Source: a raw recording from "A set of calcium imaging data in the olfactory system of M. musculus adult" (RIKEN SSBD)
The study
In vivo two-photon GCaMP imaging at several levels of the adult mouse olfactory system, comparing activity during nasal airflow and during odors at several dilutions.

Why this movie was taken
It is one trial of a concentration series (amyl acetate and ethyl hexanoate at several dilutions, plus blanks). Here a living, tracheotomized mouse gets amyl acetate 1:100 (read from the file label) under artificial sniffing, one cycle per 0.6 s (inferred). GCaMP3 (brighter when calcium rises) is in mitral/tufted cells of the olfactory bulb; that these are dendrites in glomeruli is inferred. Both panels show the same 509 x 24 µm strip, 0.66 µm per displayed pixel. Top: fluorescence in gray, fixed contrast, gamma 0.8, lightly smoothed. Bottom: dF/F against the mean of 48-53 s, 4 µm blur: black no change, red +30%, yellow +80%, white +150% or more, blue -25%, cyan -50%. There are 207 frames, 0.106 s apart, each the mean of 3 scans, covering 48.0-69.8 s of a 73 s recording. Odor timing was not recorded; onset near 55 s is inferred from other sampled trials, offset is unknown. There is no breathing trace, no motion or bleaching correction, and detector offset is not subtracted. The trial was not chosen for its content and may be uneventful.

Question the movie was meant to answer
Does calcium signal in the strip change during the trial, and if so when, where, in which direction, and with any relation to the sniff cycle?

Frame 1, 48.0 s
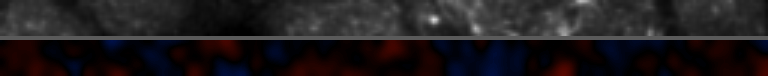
The strip probably crosses several glomeruli of the olfactory bulb, where mitral and tufted cells spread their apical dendritic tufts. GCaMP3 in these cells gives finely textured, rounded territories. Darker gaps separate them, likely unlabelled periglomerular cells, glia or vessels. One stretch right of the middle holds the brightest spots, perhaps thick dendrites or tufted cell bodies with more indicator; resting brightness alone does not show that they are more active.

In the mouse, each glomerulus collects axons of sensory neurons expressing one odorant receptor. These axons release glutamate onto the tufts, and the resulting depolarization and spikes admit calcium, while periglomerular and short-axon cells can restrain the output. Neighbouring glomeruli can therefore respond differently to amyl acetate. Because the trachea is bypassed, nasal airflow is set by the artificial sniff, and known airflow-sensitive sensory neurons could drive calcium every 0.6 s even without odor. GCaMP3's slow decay would blur that rhythm.

At this moment, before the inferred odor onset, the dendrites appear to be at baseline. Calcium deviations are weak, of both signs, and patchy within single territories rather than filling any one of them, so noise or slight tissue motion could explain them. One frame cannot reveal sniff coupling.

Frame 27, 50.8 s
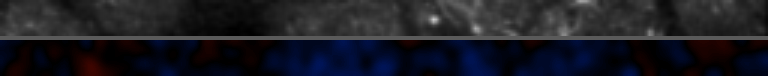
The dendritic tufts are still at baseline: no glomerulus builds a lasting calcium rise, and the resting structure stays the same, as expected before the inferred odor onset. The small deviations, however, now fill whole territories. The leftmost territory is above its mean at 48.4 s while its neighbour and the right-hand tufts are below. The signs largely reverse at 49.4 s and return at 50.3 s, and by 50.8 s the broad central territory is slightly low.

Photon noise alone should not respect glomerular borders, so the tufts may share weak input, perhaps from airflow-sensitive sensory neurons. Over these cycles the swings, only about 2-5% in size, repeat close to every 0.6 s, the inferred sniff. The leftmost territory runs about half a cycle away from the others, whose highs nearly coincide. Such glomerulus-specific timing suits airflow-driven input, because glomeruli are known to differ in when they fire within a sniff. Breathing-driven movement in depth remains possible. Without a breathing record, the match to the sniff rests on the period alone.

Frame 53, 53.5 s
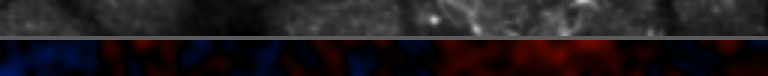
The tufts in the brightly textured territory right of the middle still swing weakly around baseline, on every inferred sniff. This territory is slightly high at 51.2 s, clearly low at 52.1 s, near zero at 52.6 s and high again at about 53.0 and 53.5 s, one 0.6 s cycle apart. The swings are about 5% there and 2-3% in the other territories. The leftmost territory stays about half a cycle away, high at 52.6 s and low as the right territory peaks. That opposite timing has now held through every few cycles since the start, so sniff coupling is a steady feature of these resting tufts.

Known airflow-sensitive sensory neurons could release glutamate at each sniff, with inhibition or receptor type probably setting the timing of each glomerulus. Sniff-locked movement in depth remains an alternative, although the dendrites stay in place laterally. The highs at the end belong to two successive cycles; they do not show a sustained rise or an odor response.

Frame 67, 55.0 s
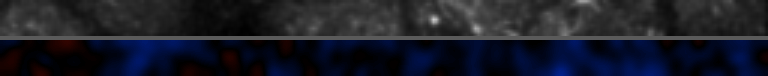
The mitral/tufted dendrites show no odor response up to 55.0 s. The territory right of the middle falls from its high at 53.5 s to slightly below its mean at 53.7 s, so that high was not the start of a sustained rise. It is weakly raised at 54.2 and 54.8 s and low at 54.5 and 55.0 s, still following the inferred 0.6 s sniff. The leftmost territory rises to about +9% at 53.8 s as the right one falls, again in the opposite part of the cycle.

These reversals take about 0.2 s, but they amount to only several percent of resting fluorescence. If ongoing firing keeps some GCaMP3 calcium-bound at rest, a short pause between sniff-driven bursts could produce dips of this size, so their speed does not rule out calcium. In other work, sniff-locked GCaMP signals occur in single mitral and tufted cells without odor (PMC7378796). At 54.5 s the dip spreads across much of the strip, including the leftmost territory weakly, so a little shared movement in depth may be added. Odor may not yet have reached the epithelium.

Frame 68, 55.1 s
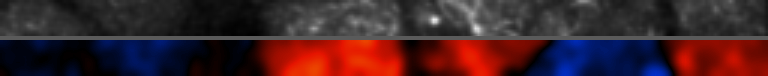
The mitral/tufted tufts now begin what is probably the odor response. Within one 0.1 s frame, calcium signal jumps from about baseline to roughly +30% across the broad central territory, and to about +20% in the territory just right of the middle and the rightmost one. Receptor neurons sensitive to amyl acetate have probably fired together on the first odor-laden inhalation, releasing enough glutamate to make these tufts spike.

Movement is a poor explanation: the rise far exceeds the earlier swings, stops sharply at glomerular borders, and leaves the dendrites in place. It also comes one 0.6 s cycle after the 54.5 s dip, so it breaks the earlier pattern.

The territory between the two right-hand responders stays slightly low, as do the left ones. It was already low at 55.0 s, so inhibition is not shown. The bright stretch I treated as one territory probably contains at least two glomeruli with different tuning.

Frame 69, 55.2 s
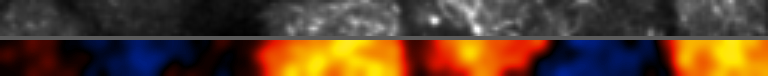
The responding tufts keep accumulating calcium, which supports reading the jump at 55.1 s as a real odor response. In about 0.1 s the broad central territory climbs to roughly +60-80%, and the one just right of the middle to about +40-75%. The rightmost, which was weaker a frame ago, catches up with the central one. It may have received its receptor-neuron input slightly later, or be rising more steeply, but one-frame spacing cannot separate these. Mitral and tufted cells are probably still spiking within the same inhalation, although GCaMP3 also lags calcium, so part of this climb may be the indicator catching up.

The borders hold as the signal roughly doubles: the territory between the two right-hand responders stays slightly low, and its edge barely moves. Excitation is therefore not visibly spreading into it, as expected if each glomerulus follows its own receptor input. Its small dip has not deepened, so inhibition remains unproven. The leftmost territory is only faintly positive, within its earlier swings.

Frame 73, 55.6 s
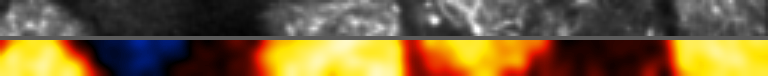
A second wave of odor input recruits the leftmost glomerulus. Its tufts are near baseline at 55.2 s, then reach about +45% at 55.3 s and about +100% by 55.5 s, roughly 0.2 s behind the central territory. This glomerulus already ran in a different part of the sniff cycle from the others before odor, so the lag may express its own sniff timing. A threefold weaker amyl acetate trial of the series shows a similar lag of about 0.2 s, which gives no support to slow threshold crossing by insensitive receptors; later odor arrival or brief early inhibition remain possible. The earlier responders slow their climb from about 55.4 s, with the central and rightmost territories near +100% and the one right of the middle lower, as receptor drive eases within the sniff.

The territory between the right-hand responders turns weakly positive at 55.4 s, then eases to about +5% by 55.6 s. This resembles its earlier sniff-paced swings, and a weak odor response cannot yet be separated from them. The leftmost's neighbour sits at about -7% and does not make its usual upswing in this cycle. That hints that its airflow-driven input is being suppressed, though one missed cycle is slender evidence.

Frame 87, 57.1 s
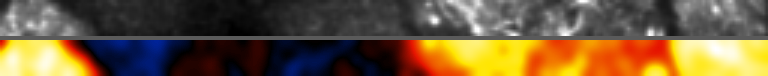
The glomeruli now diverge, with some sustaining their odor response while the central one shuts off. Its tufts fall from about +100% at 55.6 s to about +35% at 56.4 s and to baseline by 57.1 s, without recovering on later sniffs. The dendrites dim in place, and this slope fits GCaMP3 decay after firing largely stops. Odor has probably not ended, since the other responders stay high. Receptor-neuron adaptation or depolarization block at this strong dose, or inhibition from periglomerular and short-axon cells, could silence the central tufts.

The territory between the right-hand responders climbs in steps to about +45%, with one small spot, perhaps a tufted cell body, higher still: a slow odor response, well above the roughly +10% drift in a blank trial.

The sustained responders are driven again on every sniff. The rightmost peaks near 55.8, 56.4 and 57.0 s and the leftmost about 0.2 s later each time, both swinging by roughly 15-20% around their plateaus. The leftmost's neighbour instead stays flat near -7%, having lost the sniff-paced swings it showed before odor. Movement would not spare one territory, so its airflow-driven activity is probably suppressed, by lateral inhibition or by the odor acting on its receptor neurons.

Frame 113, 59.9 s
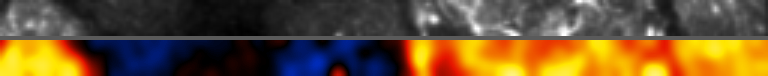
The responding glomeruli hold a long, sniff-paced odor response that is now weakening, while the central one stays silent. Averaged over a sniff, the leftmost and rightmost tufts decline from above +100% to about +80% and +70%, probably because receptor neurons adapt or local inhibition builds. On top of this decline both swing by about 15-20% every 0.6 s. The rightmost is low at 58.5, 59.1 and 59.7 s and recovers at 58.8, 59.4 and about 60 s, while the leftmost peaks near the rightmost's lows. The slower territory keeps its rise, now matching its fading neighbour.

The central tufts settle near -7% and no longer show even their resting sniff rhythm; the leftmost's neighbour is equally flat. Loss of airflow-driven firing, through inhibition or unresponsive receptor neurons, explains this better than a change of focus or bleaching, which would not erase a rhythm.

A bright process at the border between the central territory and the one to its right brightens slowly, from about +30% at 57.5 s to about +70% by 59.9 s. It does so in place, and the same slow rise occurs in a weaker amyl acetate trial but not in a blank. Odor-driven calcium in a local cell or dendrite is therefore likely, although odor-evoked tissue movement in depth could contribute.

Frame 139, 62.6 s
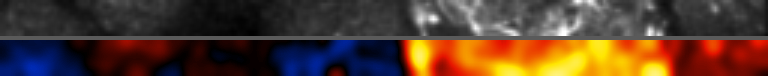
The outer responding glomeruli now lose their drive, probably because the odor has ended and is clearing from the nose. The leftmost tufts still peak on each sniff, at about +95% at 60.3 and 60.8 s. The next peak fails: they fall to about +40% at 61.2 s, baseline at 61.7 s and slightly below by 62.2 s, dimming in place. The rightmost has one more sniff peak at 61.1 s, then drops to about +20% by 62.6 s. The leftmost therefore misses a wave that the rightmost still receives, as less sensitive receptors would, though its later place in each sniff may matter as well.

The two territories between the central and rightmost ones stay raised. The slower one even brightens, to about +80% at 62.2 s, just as the outer glomeruli fall quiet. GCaMP3 decay cannot explain this; lingering odor, released inhibition or an offset response could. Offset responses to isoamyl acetate are known in glomerular-layer neurons of the mouse (PMC3578271).

The leftmost's neighbour rises from about -7% to an average of about +5% as the leftmost falls silent, and its sniff-paced swings return. That timing fits release from lateral inhibition or from direct suppression by the odor. The central tufts do not recover, which gives no support to depolarization block.

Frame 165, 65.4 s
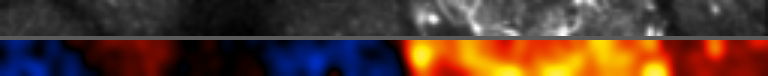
The two territories between the central and rightmost glomeruli keep an elevated calcium signal more than three seconds after the leftmost tufts shut off, mostly about +50-75% by 65.4 s. Their receptor neurons may still bind residual odor, or firing may outlast it, for example through recurrent dendritic excitation. Both are still driven on each sniff, but at different times: the slower territory brightens while its neighbour dips, as at 64.0 s. The slower one swings by about 13%, more than twice its resting swing, and before odor the two peaked nearly together, so odor has shifted the timing of its drive. A change of focus could add to the sharpest structures but explains neither this rhythm nor its shift.

The rightmost tufts keep a weak remnant near +20%, higher at 63.0, 63.6 and 65.4 s than at 64.4 and 64.9 s, in step with the sniff. The leftmost's neighbour now averages about +7% with its sniff rhythm restored, in contrast to its flat, lowered signal during the odor.

The leftmost and central tufts stay about 8-10% below baseline and show almost no sniff rhythm. The strongly driven glomeruli have thus lost their resting airflow response, through adapted receptor neurons or lasting inhibition. Movement common to the strip cannot be large either, since these tufts hold so still.

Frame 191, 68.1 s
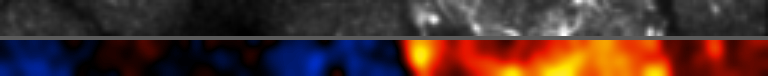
The tufts now show sniff-paced activity on a slowly fading after-response. The territory right of the middle and the leftmost's neighbour are both higher at 65.4, 66.7 and 67.2 s, and lower at 65.8, 66.3, 67.7 and 68.1 s. These groups fall in opposite halves of the inferred 0.6 s cycle. The slower territory tends the other way, strongest at 65.8 s and weaker at 66.7 s. The rightmost peaks about 0.1 s after the slower one and is high at 67.7 s. Such intermediate timings do not fit one rigid movement in depth, and the silent central tufts hardly vary at all, so differently timed airflow or residual-odor input probably drives each glomerulus.

The plateau keeps fading, from sniff averages of about +60% to +47% in the slower territory and from about +50% to +35% in its neighbour. A gradual fall with a persisting rhythm points to slowly ebbing drive. Only the bright process at the central territory's border neither fades further nor follows the sniff, so slow calcium or a small change of focus there remains open.

The leftmost's neighbour dips toward zero between sniffs, as rhythmic airflow input would make it, and keeps the swings it regained when odor drive ended. The leftmost and central tufts remain about 9% below baseline.

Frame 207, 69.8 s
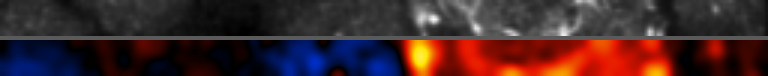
The mitral/tufted network ends the trial with sniff-paced fluctuations and no new odor response. The slower territory shows the pacing most strongly, swinging between about +30% and +55%. The rightmost tufts peak shortly after it, near 68.2, 68.9 and 69.4 s, and fall toward +10% at 68.6, 69.2 and 69.8 s. A drop of about 10% in 0.2 s is compatible with GCaMP3 decay as fast as that of the leftmost tufts when they shut off, so the speed does not demand movement. Airflow-sensitive receptor neurons or residual odor could drive this rhythm.

The slower territory and its neighbour reach about +20-40% at 69.8 s, though this frame also catches the low part of their cycle. The process at the central territory's border stays near +70% without fading, unlike the tufts beside it: slow calcium in a separate cell or a local change of focus could hold it up.

The leftmost tufts remain about 8% below baseline, with a faint sniff rhythm at its old timing perhaps returning, while the central ones stay flat near -9%. Because their rhythm was lost along with the signal, lingering inhibition or adapted receptor neurons explain this better than bleaching or focus, which may still contribute to the small offset.

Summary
Each glomerulus gathers receptor neurons of one type, whose glutamate excites mitral and tufted dendrites; the resulting calcium brightens GCaMP3, while local inhibitory cells can limit the output. From 48.0 to 55.0 s the tufts fluctuated by 2-5% with the inferred 0.6 s sniff, the leftmost about half a cycle away from the rest. At 55.1 s the central territory, the one right of it and the rightmost brightened within one frame, probably on the first odor-laden inhalation. The leftmost followed about 0.2 s later, and these strong responders reached about +100% by 55.6 s, except the weaker one right of the middle. The central tufts returned to baseline by 57.1 s and stayed silent, while the territory between the right-hand responders rose slowly. The leftmost's neighbour dropped to about -7% and lost its sniff rhythm until the odor response ended. The leftmost cleared by 61.7 s and the rightmost fell to about +20% by 62.6 s, probably as odor left the nose. The two territories between the central and rightmost ones stayed raised and sniff-paced, fading slowly to 69.8 s.

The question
The movie answers most of this. Calcium rises strongly within sharp glomerular borders from 55.1 s; the central territory returns by 57.1 s, the outer ones by about 62 s except for a weak remnant in the rightmost, and a fading signal remains between them. Decreases are small but real in pattern: the leftmost's neighbour during the response, and the central and leftmost tufts after theirs, sit 7-10% low and lose the sniff rhythm, which bleaching or focus would not remove. The responders that stay active are driven on every inferred sniff, swinging 10-20% with a fixed timing for each glomerulus. Silent territories in the same strip hardly vary, so shared movement is minor. The blank trial shows the resting rhythm but only drifts of about 10%, supporting odor as the cause. Odor timing and breathing remain unrecorded, so the sniff link rests on the 0.6 s period.

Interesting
1. The central glomerulus silences by 57.1 s while others stay active, and loses even its airflow rhythm to the end. The weaker amyl acetate trial shows the same, so it is not peculiar to the strongest dose. Receptor adaptation or local inhibition are likely; the decline is certain, the cause is not. Imaging receptor terminals and tufts together, with GABA receptors blocked, would separate them.

2. The leftmost glomerulus's neighbour stays flat and low while its neighbours respond, then regains its rhythm as the leftmost clears. Lateral inhibition or direct suppression of its receptor neurons by amyl acetate would both fit. Silencing the leftmost's receptor input would distinguish them.

3. The leftmost starts about 0.2 s late and keeps a similar lag behind the rightmost on every later sniff, at both amyl acetate strengths opened. A fixed sniff timing explains this better than low sensitivity. More dilutions with a measured odor trace would test it.

4. The slow territory and its neighbour stay raised more than seven seconds after the leftmost clears, and the slow one now peaks at a different point in the sniff than before odor. Retained odor, released inhibition or recurrent dendritic excitation could sustain them. One border process stays bright without rhythm, where a local focal change is still possible; a calcium-insensitive reference dye would test that.

